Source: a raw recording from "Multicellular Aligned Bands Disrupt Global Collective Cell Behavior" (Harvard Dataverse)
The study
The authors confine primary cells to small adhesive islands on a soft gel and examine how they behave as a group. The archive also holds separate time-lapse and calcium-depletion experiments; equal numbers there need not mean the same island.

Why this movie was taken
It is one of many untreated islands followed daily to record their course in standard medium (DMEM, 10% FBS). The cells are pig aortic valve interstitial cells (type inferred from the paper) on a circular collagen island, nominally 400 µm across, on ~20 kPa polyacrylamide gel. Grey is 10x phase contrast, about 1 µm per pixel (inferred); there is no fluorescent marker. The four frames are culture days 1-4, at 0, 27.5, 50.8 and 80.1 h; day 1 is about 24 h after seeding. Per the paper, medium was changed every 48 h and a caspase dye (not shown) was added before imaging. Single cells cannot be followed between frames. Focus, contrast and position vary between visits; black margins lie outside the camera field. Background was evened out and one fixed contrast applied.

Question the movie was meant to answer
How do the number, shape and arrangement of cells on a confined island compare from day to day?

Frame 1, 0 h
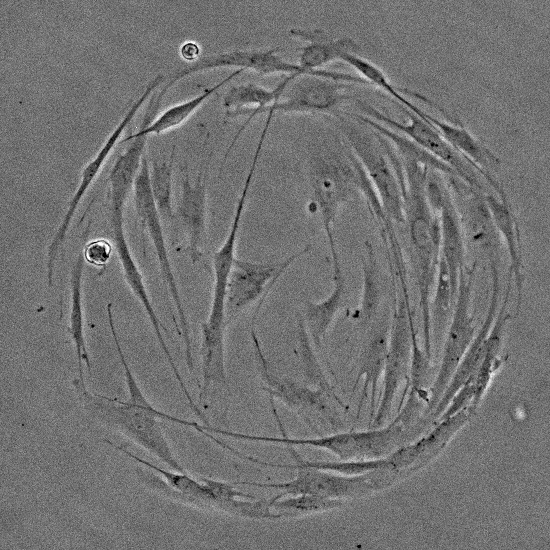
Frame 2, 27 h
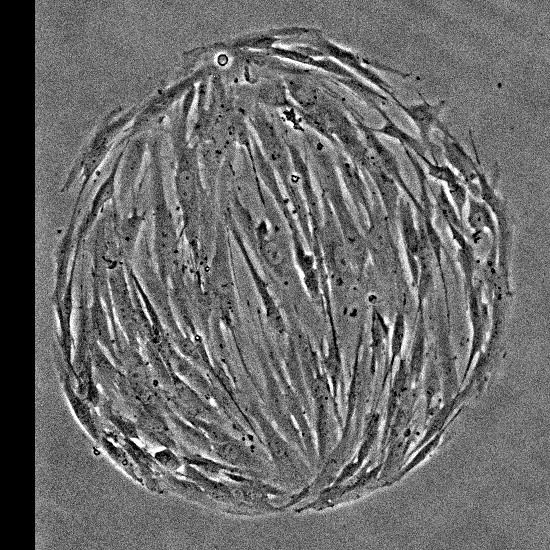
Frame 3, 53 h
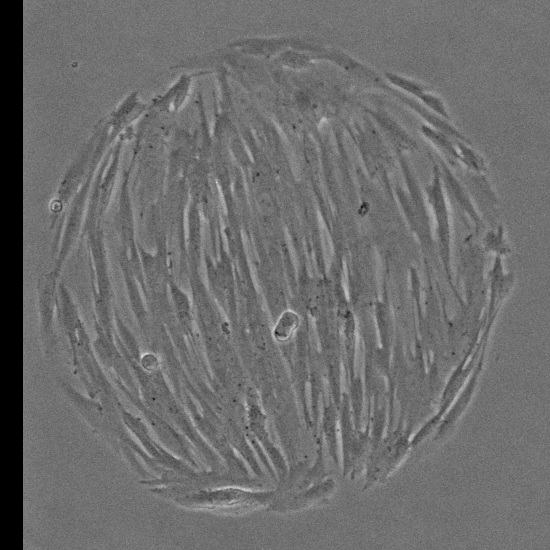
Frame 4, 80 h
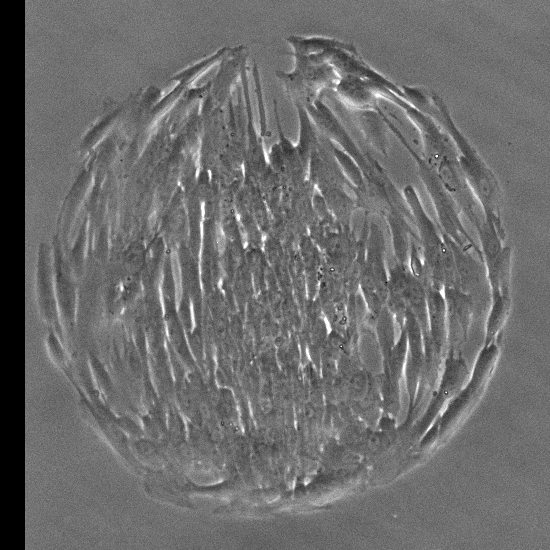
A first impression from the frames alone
The sheet opens as a deep wedge at one end of its own alignment axis while the rest of the outline holds. At 51 h a continuous crosswise arc closes the upper pole. At 80 h a bare wedge reaches inward about a fifth of the diameter, with smooth concave edges and a few straight strands. Contractile fibroblast-like sheets are known to retract or tear when tension exceeds anchorage. Here the failure is local and lies at an axis end, so alignment itself may concentrate tension there (inference). The smaller gap at 51 h lay near the opposite end. Local death, detachment or disturbance at a medium change could also have started it, and the onset falls between visits.

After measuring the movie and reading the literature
Cell sheets open near their alignment-axis ends
On four of four small round sticky islands, sheets of pig heart-valve cells that had lined up in one direction later lost their edge mostly near the ends of that direction, in some cases as a deep notch; what causes this was not tested.

The cause of these openings was not tested: no force, death or adhesion signal is in the files, and onset falls between daily visits.

Valve interstitial cells on a round island first wrap around the rim. As they fill it, the interior settles into one direction while rim cells still follow the border. At the two ends of that direction, the poles, border cells lie crosswise to the cells behind them.

In island 7-1 the upper pole is closed by a crosswise arc at 51 h and open at 80 h. Strip profiles show background-like texture from the rim inward, crossed by a few straight strands, ending at bright concave edges about 105 px in, 0.22 of the diameter. The gap is 8 degrees from the 51 h axis and 14-16 degrees from the 27 h axis. A smaller gap near the other axis end at 51 h had closed by 80 h.

All four islands opened show more rim loss near the ends of their day-2 axis than on the flanks at the last usable frame; on day 3 it is three of four, 7-1 being the exception. Random rotation gives p=0.0001-0.005 and 0.005-0.02 for these two choices across five mask settings, and 0.63-0.92 in intact day-1 and day-2 frames. In 28-1 a crosswise band on day 2 gives way to axis-parallel tips on day 3 and a deep notch on day 4. In 24-2 the upper pole opens widely.

Several results limit this. No island is significant alone. The 7-1 effect is small by mask. In 28-1 day 3 the deepest point moves 0-39 degrees off axis with mask choice. Island 22-1 has a bridge at one axis end and faint sheet that the mask partly misses, and by day 4 it has lost a whole side, not a pole. Independence of dishes is unknown.

The simplest account is directional contraction pulling crosswise rim cells off at the poles; pinned concave edges fit it. Reorientation of rim cells is a serious rival, and local death is not excluded. These are single phase images, so projection or averaging cannot produce the notches.

The source paper could not be opened. Its title and archive concern aligned bands and traction, and I recall, unchecked, that it reports raised traction and detachment at band ends; the core idea is then the authors'. The nearest paper I opened describes contractility-dependent loss of circumferential alignment all round the rim. What remains is the polar position of the gaps and one reclosure. The best next test is gap angle against day-2 axis across the archive, with the caspase images.

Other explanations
1. Pole cells reorient or migrate to follow the interior axis, so the crosswise rim is lost without mechanical failure (30%). For: 28-1 day 3 has a fringe of axis-parallel tips where a crosswise band lay on day 2. Against: deep concave notches in 7-1, 28-1 day 4 and 24-2 suggest retraction. It may be the first step. Needs time-lapse; untested.
2. Local death at the pole, where rim and interior directions conflict (10%). Caspase channel not available; untested. No cluster of round cells at the 7-1 pole at 51 h, which is weak.
3. Handling or medium change as sole cause (5%). Shared day-3 timing fits a trigger, but not the choice of axis ends.
4. Print defect in collagen: excluded for 7-1, whose pole was covered on days 1-3.
5. Imaging or processing artefact: unlikely. These are single 2D phase images with no projection or averaging. Background division and fixed contrast can hide faint sheet, and do affect 22-1 mask values, but cannot make the haloed, strand-crossed notch edges. Cropping and daily relocation shift position, and a circle was fitted per frame. Daily sampling hides onset.
6. Opening creates the alignment: disfavoured, since the axis was measured before opening.

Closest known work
Nearest paper opened: PMC8478414 (passages). Rat fibroblasts on circular patterns change from circumferential to radial rim alignment by 48 h, needing contractility and cell-cell adhesion; 3T3 stay circumferential. Same: contractile confined sheet loses tangential rim alignment. Differs: all round the rim, rigid substrate, no polar gaps in the passages read. Left as new against it: loss confined near two poles set by an earlier interior axis, and reclosure of one gap.
PMC13469578 (opened, passages): model of spontaneous holes in MDCK monolayers, associated with pairs of +1/2 defects and stress gradients. Differs: interior holes, epithelium, simulation.
PMC10334361 (source, tried, not openable): same cells and islands; probably the same core idea, from memory.
PMC5789434 (search abstract only): confined nematics place half-charge defects near the boundary around a near-uniform centre.
PMC8767198 (search abstract only): predicts defect positions for spindle-shaped cells in a disc.

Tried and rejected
First texture mask closed over the notch by halo dilation; a tighter mask still understates the 7-1 wedge, so strip profiles were used. Connected bare-area segmentation leaked and was discarded. 22-1 day 4 circle fit failed (R=145) and was left out of the rotation tests, though it goes against the pattern. First rotation test used day 4 for 7-1 only; repeated with day 3 for all, five masks and a fixed day-2 axis. High-gain view saturated. Movie 7-2 not available. Ten searches did not recover the source text.

